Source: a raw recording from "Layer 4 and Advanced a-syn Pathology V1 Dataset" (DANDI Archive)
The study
Alpha-synuclein preformed fibrils, which seed Lewy-like aggregates, were injected into mouse primary visual cortex (V1), and neuronal calcium was imaged there in vivo months later. Layer 4 was followed at 3-6 months in Scnn1a-Cre:GCaMP8s mice; another line was used for advanced pathology.

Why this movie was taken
One of many runs collected to follow activity, not selected for its content. It is a spontaneous run from live mouse 1004, 4 months after injection; whether this mouse got fibrils or was a control is not stated. Two-photon imaging of GCaMP8s, mainly in layer 4 excitatory neurons; it brightens when they fire and does not label aggregates. Left: fluorescence, fixed contrast, gamma 0.8. Right: same field, dF/F above each pixel's 30th percentile in this clip, black 0% to white +49%; fine speckle is noise, embossed edges are tissue motion. The clip covers 0-59.6 s in 150 frames (raw frames 609-1208 of 3000 at 10 Hz, 4 averaged per frame, so about 0.4 s each; brief events are blurred). Frames were resized, smoothed and rigidly aligned (largest shift 4 px); bleaching was not corrected. Spatial scale not recorded; the picture may be rotated or mirrored.

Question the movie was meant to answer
What calcium activity, if any, occurs in these V1 neurons during a spontaneous run, and where and when?

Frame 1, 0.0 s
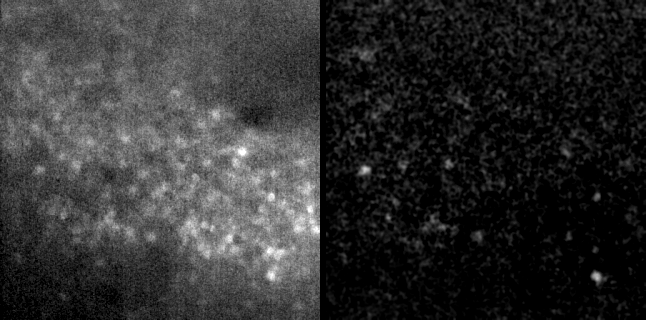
Layer 4 excitatory neurons are the main thalamic input stage of V1: they receive visual drive from the thalamus and recurrent input from their neighbours, then pass activity chiefly to layer 2/3. Each action potential opens voltage-gated calcium channels, and GCaMP8s in the cytoplasm binds the incoming calcium and brightens; the signal fades as pumps and buffers clear it. This spontaneous run asks which cells fire, and whether together or singly, without a designed stimulus sequence. Alpha-synuclein aggregates could alter such firing: nine months after striatal fibril injection, layer 2/3 somatosensory neurons were more active and more synchronous than in controls (PMC8643497). Here aggregates are unlabelled and this mouse's treatment is not stated.

Many labelled somata form a diagonal band, probably where the focal plane cuts through layer 4, dense at one end and sparser toward the other, with dimmer tissue on both sides. The dark gap at its edge is probably a blood vessel, which carries no indicator and absorbs light.

The network is sparsely active now. One soma at the lower margin of the dense end and another near the far, sparser end stand clearly above their own baselines, with a few weaker cells, while most neurons remain near baseline. Several cells bright in raw fluorescence show little dF/F, so their brightness more likely reflects indicator level or resting calcium than current firing.

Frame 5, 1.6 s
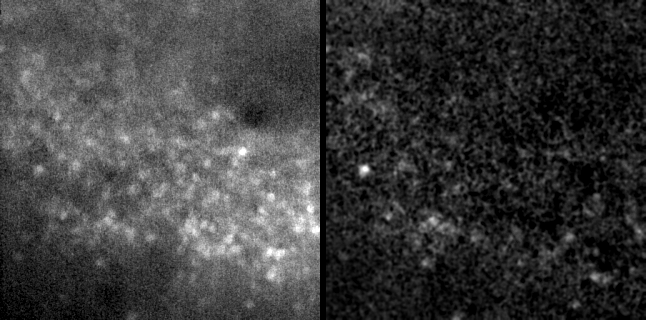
Two neurons change in opposite senses, so this stretch of layer 4 is firing cell by cell rather than as one population. The soma near the far end of the band brightens over the first 0.8 s and then stays high to 1.6 s. GCaMP8s has a half-decay of about 0.2 s in mouse brain (PMC10060165), so this plateau probably means repeated spikes or a burst keep replenishing calcium, though 0.4 s averaging hides individual spikes.

The lower-margin soma at the dense end instead fades steadily, as expected if it has stopped or slowed firing and pumps are clearing its calcium. A small cluster between them along the lower margin rises weakly, possibly neighbouring cells sharing input, or their neuropil.

By 1.6 s dF/F is also slightly raised diffusely across much of the field. That could be weak neuropil activity, but a small focal shift could also produce it.

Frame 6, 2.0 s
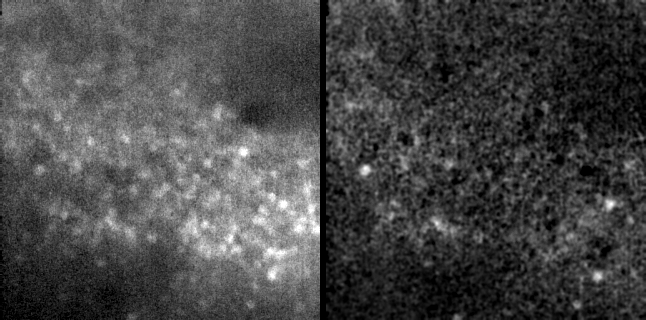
A further neuron deep in the dense half of the band has probably just fired: its soma goes from near baseline to one of the strongest dF/F signals in the field within one 0.4 s frame, and it also stands out newly in raw fluorescence. Such a fast, compact rise fits a short burst opening calcium channels faster than pumps can clear the calcium.

A soma on the lower margin, probably the one that had been fading, brightens again more modestly, perhaps resuming firing. The far-end neuron stays high, so its calcium is probably still being replenished, and the weak cluster persists. Activity therefore remains sparse, with cells joining singly.

The diffuse rise spreads further through the band, while some nearby somata lose contrast or fall below baseline. The tissue also slips slightly in this frame. Movement or refocusing explains that mixture better than neuropil activity alone, and it could also inflate the two new signals, the lower-margin one especially. Their persistence would favour firing only if neighbouring cells settle back.

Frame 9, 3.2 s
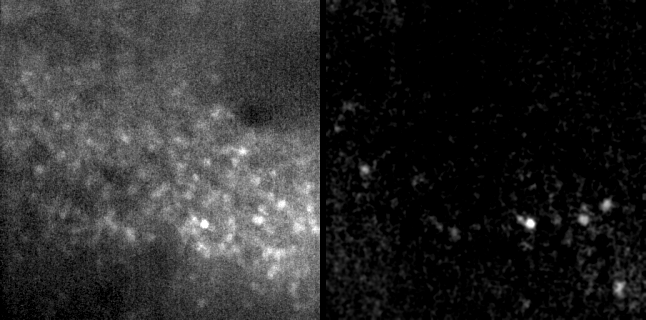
Layer 4 neurons are now firing one after another, and the test set at 2.0 s favours real firing in the cell deep in the band. It rises further to a peak at 2.4 s while the diffuse signal around it falls, then dims over 0.8 s, as expected when spiking slows and pumps and buffers clear calcium.

A second neuron, nearer the middle along the lower margin, starts at 2.4 s and is the strongest by 2.8 s, staying high at 3.2 s, so it probably fired repeatedly. A third, between these two, climbs more gradually to 3.2 s. Such staggered onsets could reflect recurrent excitation or separate inputs; the order alone cannot show that one drives the next.

The far-end neuron finally fades, suggesting its firing has slowed. The lower-margin soma that brightened at 2.0 s drops back with the diffuse signal, so its rise remains ambiguous; the signal farther out there at 3.2 s is probably another cell. The diffuse decline fits either quieter neuropil or restored focus.

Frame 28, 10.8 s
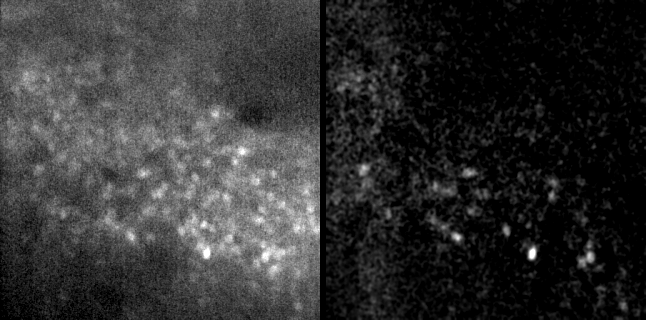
Layer 4 falls almost silent and then recruits a different, loosely grouped set of neurons. The middle lower-margin cell and its active neighbours dim through 4.4 s and are faint by 6.0 to 7.2 s, the middle cell lingering longest, as expected when firing slows and calcium is cleared. One soma beside the far-end neuron brightens at 5.6 s and is gone by 7.2 s, probably a brief burst. The tissue jolts sideways at about 4.0 to 5.2 s, which makes the weak, broad signals of that moment unreliable. From 5.6 to 7.2 s the whole field is low, which fits quiet neuropil, a focal change, or both.

Activity returns as a weak, patchy rise at 8.4 s, resolving by 9.6 s into several somata. The strongest, just outward of the earlier middle cell, is still high at 10.8 s, so it probably fires repeatedly; a lower-margin cluster persists too, and more mid-band cells and the far-end neuron brighten. Overlapping recruitment suggests shared recurrent or thalamic input, or a change in arousal. Slight refocusing could contribute, especially to the diffuse far-end rise and weaker cells, since some previously bright somata also lose contrast.

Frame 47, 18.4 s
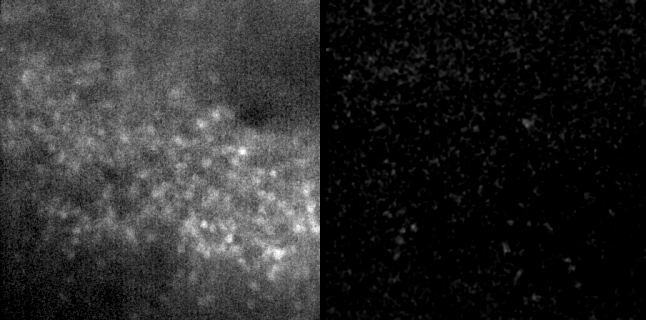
The layer 4 neurons disengage at different times, and two brief field-wide rises then interrupt the quiet. Most of the loose group is near baseline by 12.0 s, while the strong lower-margin neuron is still high then and fades through 13.2 to 14.0 s. Its spiking therefore probably outlasted that of its neighbours, since calcium clearance alone should be quicker.

One neuron beside the presumed vessel, quiet at 12.0 s, is strongest at 12.8 to 13.2 s, weaker at 14.4 s and faint by 16.0 s, as a burst followed by calcium clearance would be. A lower-margin soma toward the far end gives a shorter burst at 13.6 to 14.8 s.

The diffuse signal flashes at 12.4 s as the tissue slips sideways, then stays low from 13.2 to 14.4 s. It climbs by about 15% across the field to 15.2 s, is gone by 16.0 s, and rises again at 16.8 s before collapsing at 17.2 s. The tissue holds its lateral position through both rises, so synchronous calcium in axons and dendrites of the neuropil is plausible, though a small change in depth cannot be excluded. A small lower-margin cluster toward the far end brightens with each rise more than the tissue around it and fades by 18.0 s, suggesting local recruitment that does not spread through the band. By 18.4 s layer 4 is nearly silent.

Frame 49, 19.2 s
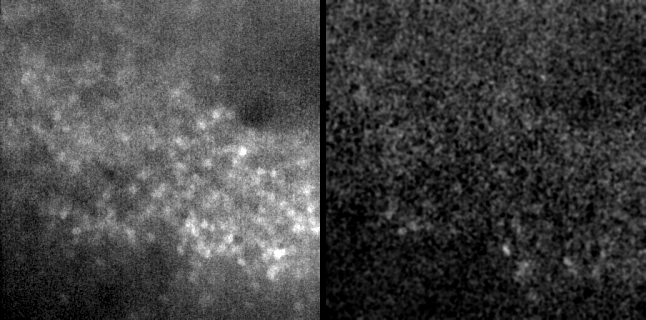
A calcium rise probably sweeps the layer 4 neuropil almost at once, although a small change of depth cannot be ruled out. The field stays near baseline through 18.8 s, then dF/F lifts by about 11% almost everywhere within one frame at 19.2 s, including the sparsely labelled tissue beyond the band, and slightly less on its lower flank. The tissue holds its lateral position, the somata keep their pattern, and their mean contrast against the surroundings grows rather than falls, which argues against a large shift. The presumed vessel does look broader for this one frame, so some movement in depth remains possible. In other V1 recordings, neuropil signals are coherent over at least 200 micrometres (PMC5519560); arousal could drive such a signal, but behaviour is not shown here.

A few lower-margin cells stand above this background. The clearest, near the middle, was already faintly raised at 18.4 and 18.8 s, so renewed spiking is plausible, but the shared rise may exaggerate its signal. Persistence after the diffuse signal settles would favour firing.

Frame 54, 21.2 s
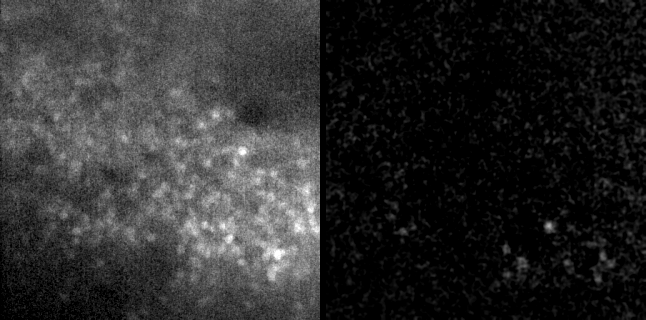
Individual layer 4 neurons keep firing as the field-wide rise subsides, so the persistence test set at 19.2 s favours real activity in a few cells. A soma just inside the lower margin, in the more densely labelled half of the band, emerges weakly at 19.6 s, is strong by 20.0 s and stays high through 21.2 s. It strengthens against a falling background, so repeated spiking is probably replenishing its calcium. The mid-margin cell clearest at 19.2 s weakens but outlasts much of the diffuse signal, consistent with slowing activity. Its neighbouring cluster persists, and a few cells farther along that half rise weakly by 20.8 to 21.2 s, perhaps through shared input.

The diffuse signal falls by about half every 0.4 to 0.8 s, first along the lower flank and later on the opposite one, while the tissue stays laterally still. A smooth decline of this kind suits calcium clearing from neuropil after a brief activation, although a slow return of depth would look similar.

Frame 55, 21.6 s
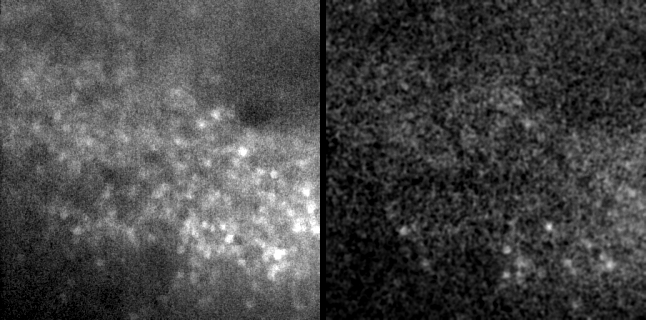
Layer 4 enters another field-wide rise, and a few neurons along the lower margin brighten more than the tissue around them. dF/F lifts by about 11% within one 0.4 s frame across most of the band and the sparsely labelled tissue beyond it, most strongly at the densely labelled end and least on the lower flank near the far end. The rise at 19.2 s was more even, so the two differ in where they are strongest. The tissue holds its lateral position, and somata gain contrast on average rather than blur, so coordinated neuropil activity is the more plausible reading, though a small change of depth cannot be excluded.

The soma just inside the lower margin stays high but stands out less from the raised background, so its calcium is maintained without clear evidence of added spiking. Several cells already weakly active strengthen, including one of a pair toward the dense end and one in the opposite half of the band. Shared thalamic or recurrent input, perhaps with arousal, could recruit such separated cells; persistence after the background falls would support firing.

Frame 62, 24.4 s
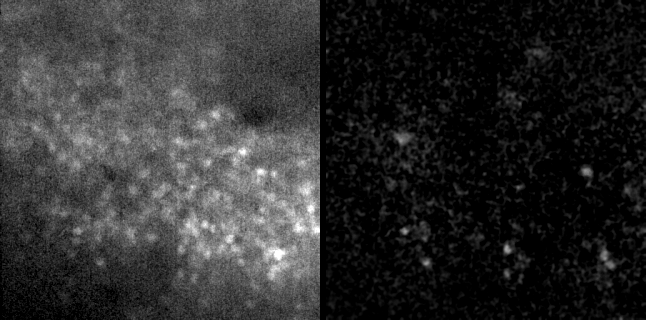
Layer 4 keeps a scattered set of neurons active as the field-wide signal falls, returns and collapses, so the test set at 21.6 s favours firing in several separated cells. The pair toward the dense end and two cells along the lower margin of the opposite half remain visible at 24.4 s. The soma just inside the lower margin instead fades almost to baseline by 23.2 to 24.0 s, as expected once its spiking stops and calcium is cleared.

Activity also passes between neighbours. One mid-margin cell brightens at 22.0 to 22.4 s, then weakens as the cell beside it becomes the strongest in the field by 23.2 s. A neuron deeper in the dense half, barely raised at 22.4 s, is also bright by then and peaks near 23.6 s. Both probably fired bursts, perhaps from shared input.

The diffuse signal wanes by 22.4 s, then returns at 23.6 s as strongly as at 21.6 s, and falls again by 24.4 s. The tissue does not visibly move, so this looks like another brief episode of neuropil activity, during which more somata are active than between the rises; a small depth change remains possible. The shared fall probably exaggerates these cells' final dimming.

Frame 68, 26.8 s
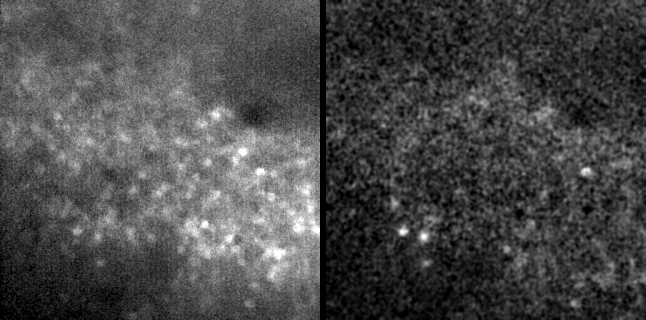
Layer 4 activity narrows to a few persistently active neurons while most of the scattered set drops out. The neuron deep in the dense half, probably the one that peaked near 23.6 s, stays high throughout, even when the field-wide signal collapses at 25.6 to 26.0 s, so continued spiking probably keeps replenishing its calcium. In the opposite half, one lower-margin soma strengthens to 25.2 s as a close neighbour emerges. Both dim by 26.0 s, then brighten again by 26.8 s, when the neighbour gains most. They may share recurrent or thalamic input.

The mid-margin cell brightens again to 25.2 s and is near baseline by 26.0 s. A soma deeper in the opposite half fades too and does not recover when the background returns, which supports stopped firing over a shared dimming.

The diffuse signal rises at 24.8 s and again, by about 16%, at 26.4 to 26.8 s. The tissue holds its lateral position and somata gain contrast, so neuropil activity is the likelier source of that second rise; it may still lift the pair's recovery, so their persistence once it falls will matter.

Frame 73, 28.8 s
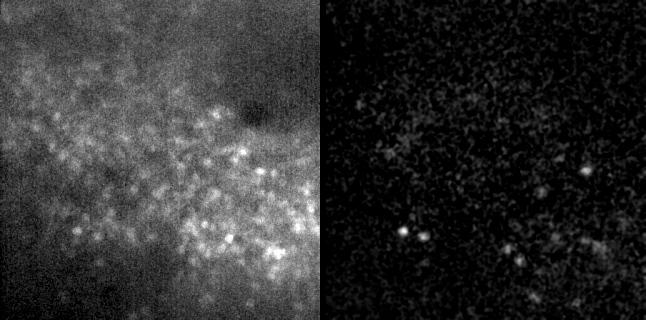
A few layer 4 neurons keep firing while the field-wide signal drains away, so the pair's recovery at 26.8 s was probably real activity. Both lower-margin cells stay bright through 28.0 s, then separate: the one farther from the dense end remains the strongest in the field at 28.8 s, probably still spiking, while its partner weakens. Shared input may have recruited them, but their firing is not locked together.

The persistent neuron deep in the dense half strengthens at 27.2 s as a close neighbour appears. It holds this level to 28.4 s, while the neighbour fades and is nearly gone by 28.8 s, suggesting a briefer response. A soma on the lower flank also peaks at 27.2 s, then declines. Two weak mid-margin cells outlast the background, consistent with modest continued firing.

The diffuse signal falls most sharply between 28.4 and 28.8 s, from quieter neuropil, refocusing or both, which may exaggerate the deep neuron's final dimming.

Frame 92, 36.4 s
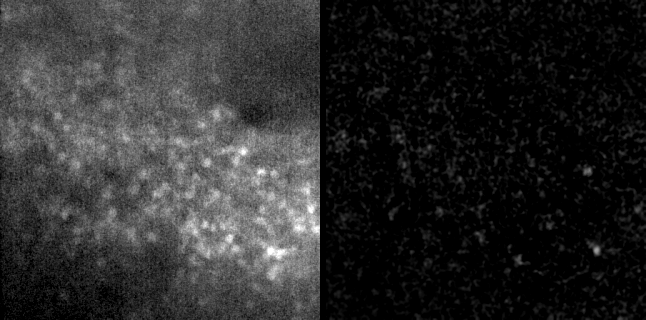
Layer 4 activity passes through a changing set of neurons before nearly falling silent. One of the two weak mid-margin cells strengthens by 30.0 s and stays bright through 34.0 s, even when the diffuse signal drops at 31.2 s, so it probably keeps spiking; its partner is nearly gone by then. In the opposite half, the inner member of the lower-margin pair fades and the outer one declines slowly, while a soma immediately beside the outer one appears by 29.6 s, matches or exceeds it at 30.0 to 30.4 s and stays raised to about 34 s. Neighbours here thus take over from one another rather than firing as a unit.

Shorter responses follow: a cell on the lower flank stands out at 32.8 s, also in raw fluorescence, then one inside the dense half at 34.0 s, then one in the bright cluster near the dense end at 35.2 s. These probably reflect separate bursts; their order does not establish a chain.

The deep neuron dims at 31.2 s, recovers at 32.8 s and weakens again, roughly with the background, so intermittent firing and a shared signal change are hard to separate. By 36.4 s only the dense-end cell, already fading, and faintly the deep dense-half neuron remain, and the quiet field fits waning drive.

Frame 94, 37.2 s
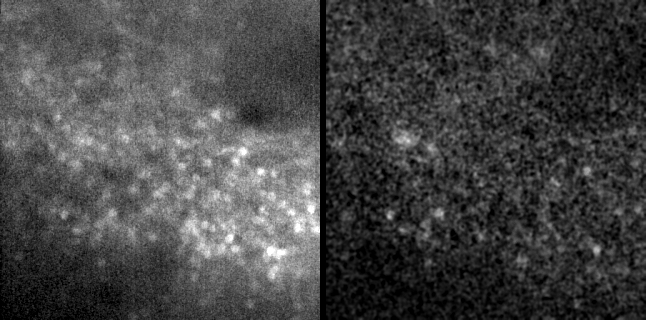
Layer 4 comes out of its near-silence, and the clearest recruitment is in the half of the band opposite the dense end. One lower-margin soma there strengthens from 36.8 s, and a second joins by 37.2 s. Deeper in the band, a patch broader than one soma rises faintly and then sharply, with a smaller neighbour beside it, and the patch also brightens in raw fluorescence. It is probably a few adjacent cells with their neuropil, perhaps sharing recurrent or thalamic input.

The dense-end cell holds its signal rather than continuing to fade, as does the weaker cell deeper in that half.

dF/F also climbs by about 12% over two frames, nearly evenly across the field and including sparsely labelled tissue. The tissue does not shift sideways and the somata keep their pattern, so neuropil activity is the likelier source, although a small depth change cannot be excluded. The new local signals exceed this background, but persistence after it falls would make firing more convincing.

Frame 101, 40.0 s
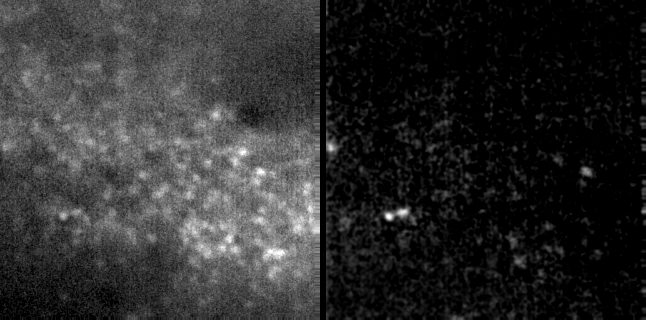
Three widely separated layer 4 neurons fire together for about two seconds, so the persistence test set at 37.2 s favours real activity in part of that recruitment. The small neighbour of the broad patch and the deeper dense-half cell are both strong by 37.6 s, and the lower-margin soma strengthens by 38.0 s. All three stay high through 39.2 s while the diffuse signal declines, so repeated spiking probably replenishes their calcium, perhaps under shared thalamic or recurrent drive. The patch and the second lower-margin soma instead fade within about a second, suggesting briefer input.

The three then separate: the patch's neighbour weakens at 39.6 s and is gone by 40.0 s, the dense-half cell dims, and the lower-margin soma persists. A cell touching it brightens abruptly by 40.0 s, against a collapsing background, and stands out in raw fluorescence too, so a burst is likely. Fine distortion at 39.6 to 40.0 s indicates tissue movement, which probably exaggerates the collapse and leaves a new signal at the far edge uncertain.

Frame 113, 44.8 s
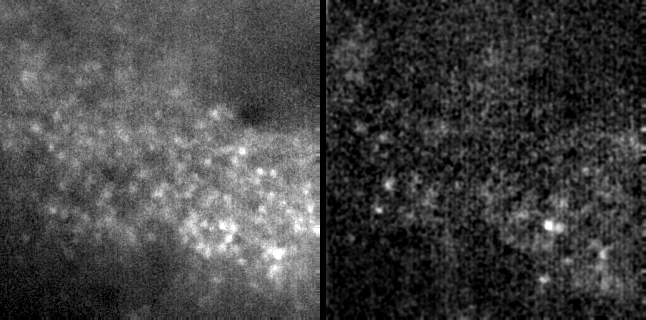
Layer 4 shifts its activity to new neurons, and the most sustained firing moves into the dense half of the band. Two neighbouring somata near the lower margin emerge by 41.6 s. One becomes the stronger by 42.4 s, and both stay raised through 44.0 s although the diffuse signal falls, so repeated spiking probably replenishes their calcium, perhaps through shared input. A smaller soma on the lower flank persists alongside them.

The deeper dense-half cell recovers at 40.8 s, probably with another burst, then fades almost to baseline by 44.0 s. In the opposite half, the touching pair weakens within 0.8 s; a soma just outward of it and another deeper in the band peak near 41.6 s, then decline. A further cell between these strengthens by 44.0 to 44.8 s, so local recruitment continues.

By 44.8 s dF/F rises across the field, most at the dense end and least on the lower flank. Neuropil activity or refocusing could explain this, and it may inflate the sustained pair's final brightening.

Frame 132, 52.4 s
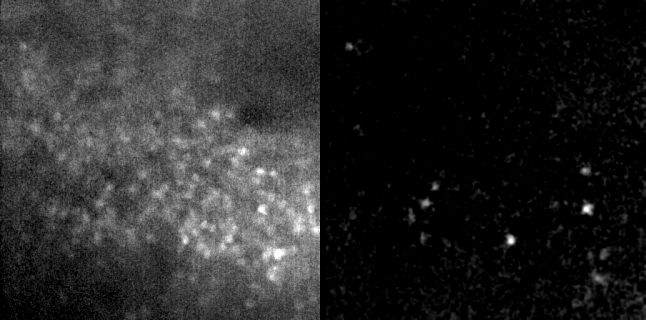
Layer 4 replaces its earlier active pair with a new, longer-lasting set of neurons, and several keep firing after the field-wide signal collapses. In the dense half, one member of the pair fades while the other becomes the stronger by 47.2 s. It too is nearly gone by 51.2 s, so their spiking is not locked together even if they share input.

A lower-margin neuron at the edge of that half emerges at 46.0 s and is strong from 47.2 to 51.2 s. A deeper one strengthens from 47.2 s, peaks near 50.0 s and also stands out in raw fluorescence; another joins by 51.2 s. In the opposite half, one soma is bright by 48.8 s and a close neighbour by 50.0 s. Such plateaus probably reflect repeated spiking, perhaps under overlapping recurrent or thalamic drive.

The far end is recruited as well: at least four separate somata or small patches there brighten together at 49.2 to 49.6 s and fade within about a second, a more synchronous and briefer response than in the dense half. Two of them smear into a streak at 50.0 s, when the tissue is moving slightly. By 52.4 s, quieter neuropil, refocusing or both remove the diffuse signal, probably exaggerating the survivors' dimming.

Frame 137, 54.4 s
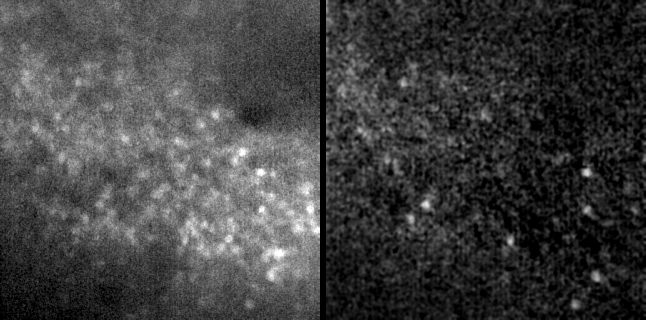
The long-lasting layer 4 set winds down, then a partly new set is recruited as a field-wide rise begins. The lower-margin neuron and the deeper dense-half neuron fade gradually from 52.4 s and stay weakened when the background rises at 54.0 s, so slower firing with calcium clearance explains their dimming better than a shared signal drop. A dense-end soma sharpens against the quiet field at 52.8 s and persists through 54.4 s, consistent with repeated spiking.

At 54.0 s dF/F lifts by about 10% within one frame across the field, growing strongest toward the far end by 54.4 s instead of the dense end. A slight sideways shift follows only at 54.4 s, after the rise has begun, so lateral movement may colour the later frame but does not explain the onset; neuropil activity, perhaps linked to arousal, fits better.

The dense-half neuron nearest the presumed vessel strengthens, also in raw fluorescence. By 54.4 s two neighbours in the opposite half rebrighten and a lower-flank soma appears. Shared input could recruit these cells, but persistence is needed to separate firing from the shared rise.

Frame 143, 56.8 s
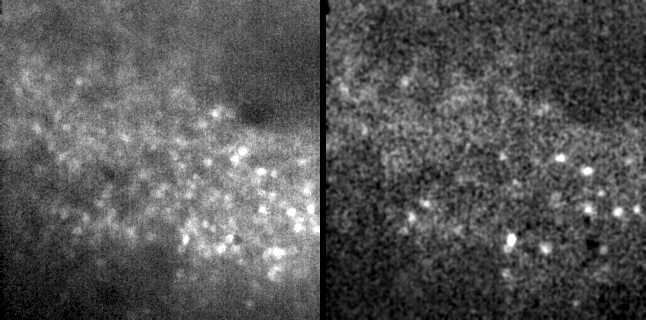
Layer 4 recruits its densest set of co-active neurons so far in the dense half, and the persistence test set at 54.4 s favours real firing in several of them. A lower-margin soma at the edge of that half, probably the one that had faded, strengthens to 55.2 s and stays at the top of the range through 56.8 s, so repeated spiking probably keeps replenishing its calcium. A neighbour along the margin joins at 55.2 s, as does a deeper cell that is strong by 55.6 s and clearly brighter in raw fluorescence. Another, nearer the presumed vessel, fires by 56.4 s beside the already active neuron. Staggered onsets with overlapping plateaus suggest shared recurrent or thalamic drive.

The pair in the opposite half trades dominance: one peaks at 54.8 s and wanes as its partner recovers by 56.0 s. The dense-end soma, raised for more than two seconds, and the briefer lower-flank soma fade by 55.2 s.

The diffuse signal stays raised throughout, so these cells fire on an already lifted background, and it climbs a further 8% or so at 56.8 s with a slight alignment shift. Motion may contribute to that final lift, though most of these cells were bright beforehand.

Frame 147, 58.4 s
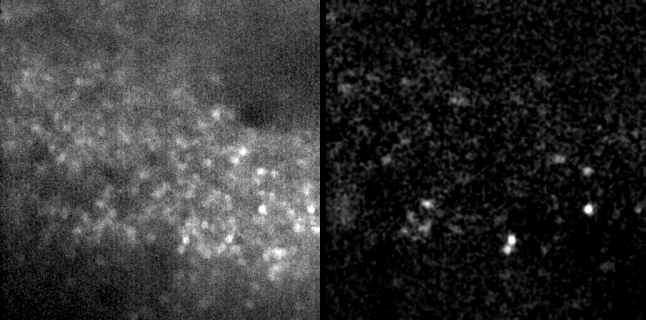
Layer 4's dense co-active set breaks up, leaving a few neurons that probably keep spiking as the field-wide signal drains away. The strong lower-margin soma at the edge of the dense half stays high throughout, while a cell touching it emerges at 57.2 s and is bright by 57.6 to 58.0 s. A deeper neuron also strengthens and remains bright in raw fluorescence at 58.4 s. Their neighbours drop out sooner: the second lower-margin cell and a deep cell both dim over about a second, and the two near the presumed vessel weaken progressively, as expected when firing slows and calcium is cleared. Neurons recruited together thus disengage separately.

In the opposite half, the inner member of the pair recovers at 58.0 s against a falling background, which favours renewed firing.

The diffuse signal peaks at 57.6 s toward the far end, the strongest field-wide rise of the clip, with a brief local patch, then drops steeply to 58.4 s. Quieter neuropil, refocusing or both could explain this and exaggerate the weaker cells' final dimming.

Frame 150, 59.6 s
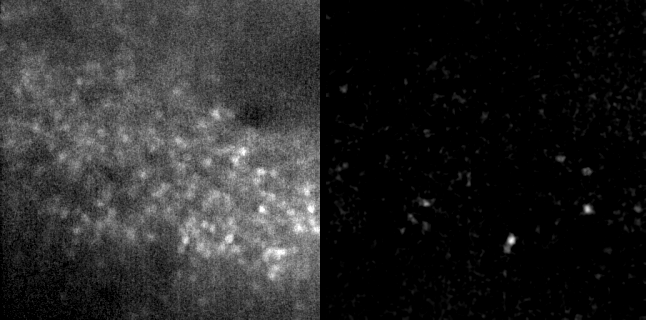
Layer 4 ends the clip approaching silence, its last active neurons winding down at different rates. In the touching lower-margin pair at the edge of the dense half, one soma remains the strongest in the field at 59.6 s, only moderately dimmer, while its partner fades first. The surviving cell is therefore probably still spiking, perhaps more slowly. The deeper dense-half neuron is strong through 58.8 s, then weakens over the next 0.8 s, consistent with slowing spikes and calcium clearance. The two cells near the presumed vessel and the inner cell of the opposite-half pair decline too, leaving faint signals.

The diffuse signal keeps falling, to one of its lowest levels by 59.6 s. Quieter neuropil fits this gradual decline, though slight refocusing may exaggerate the shared dimming.

Over this minute, activity was sparse and shifting, with loosely overlapping groups separated by quiet periods and punctuated by brief field-wide rises. Without known treatment or labelled aggregates, this pattern cannot be attributed to alpha-synuclein.

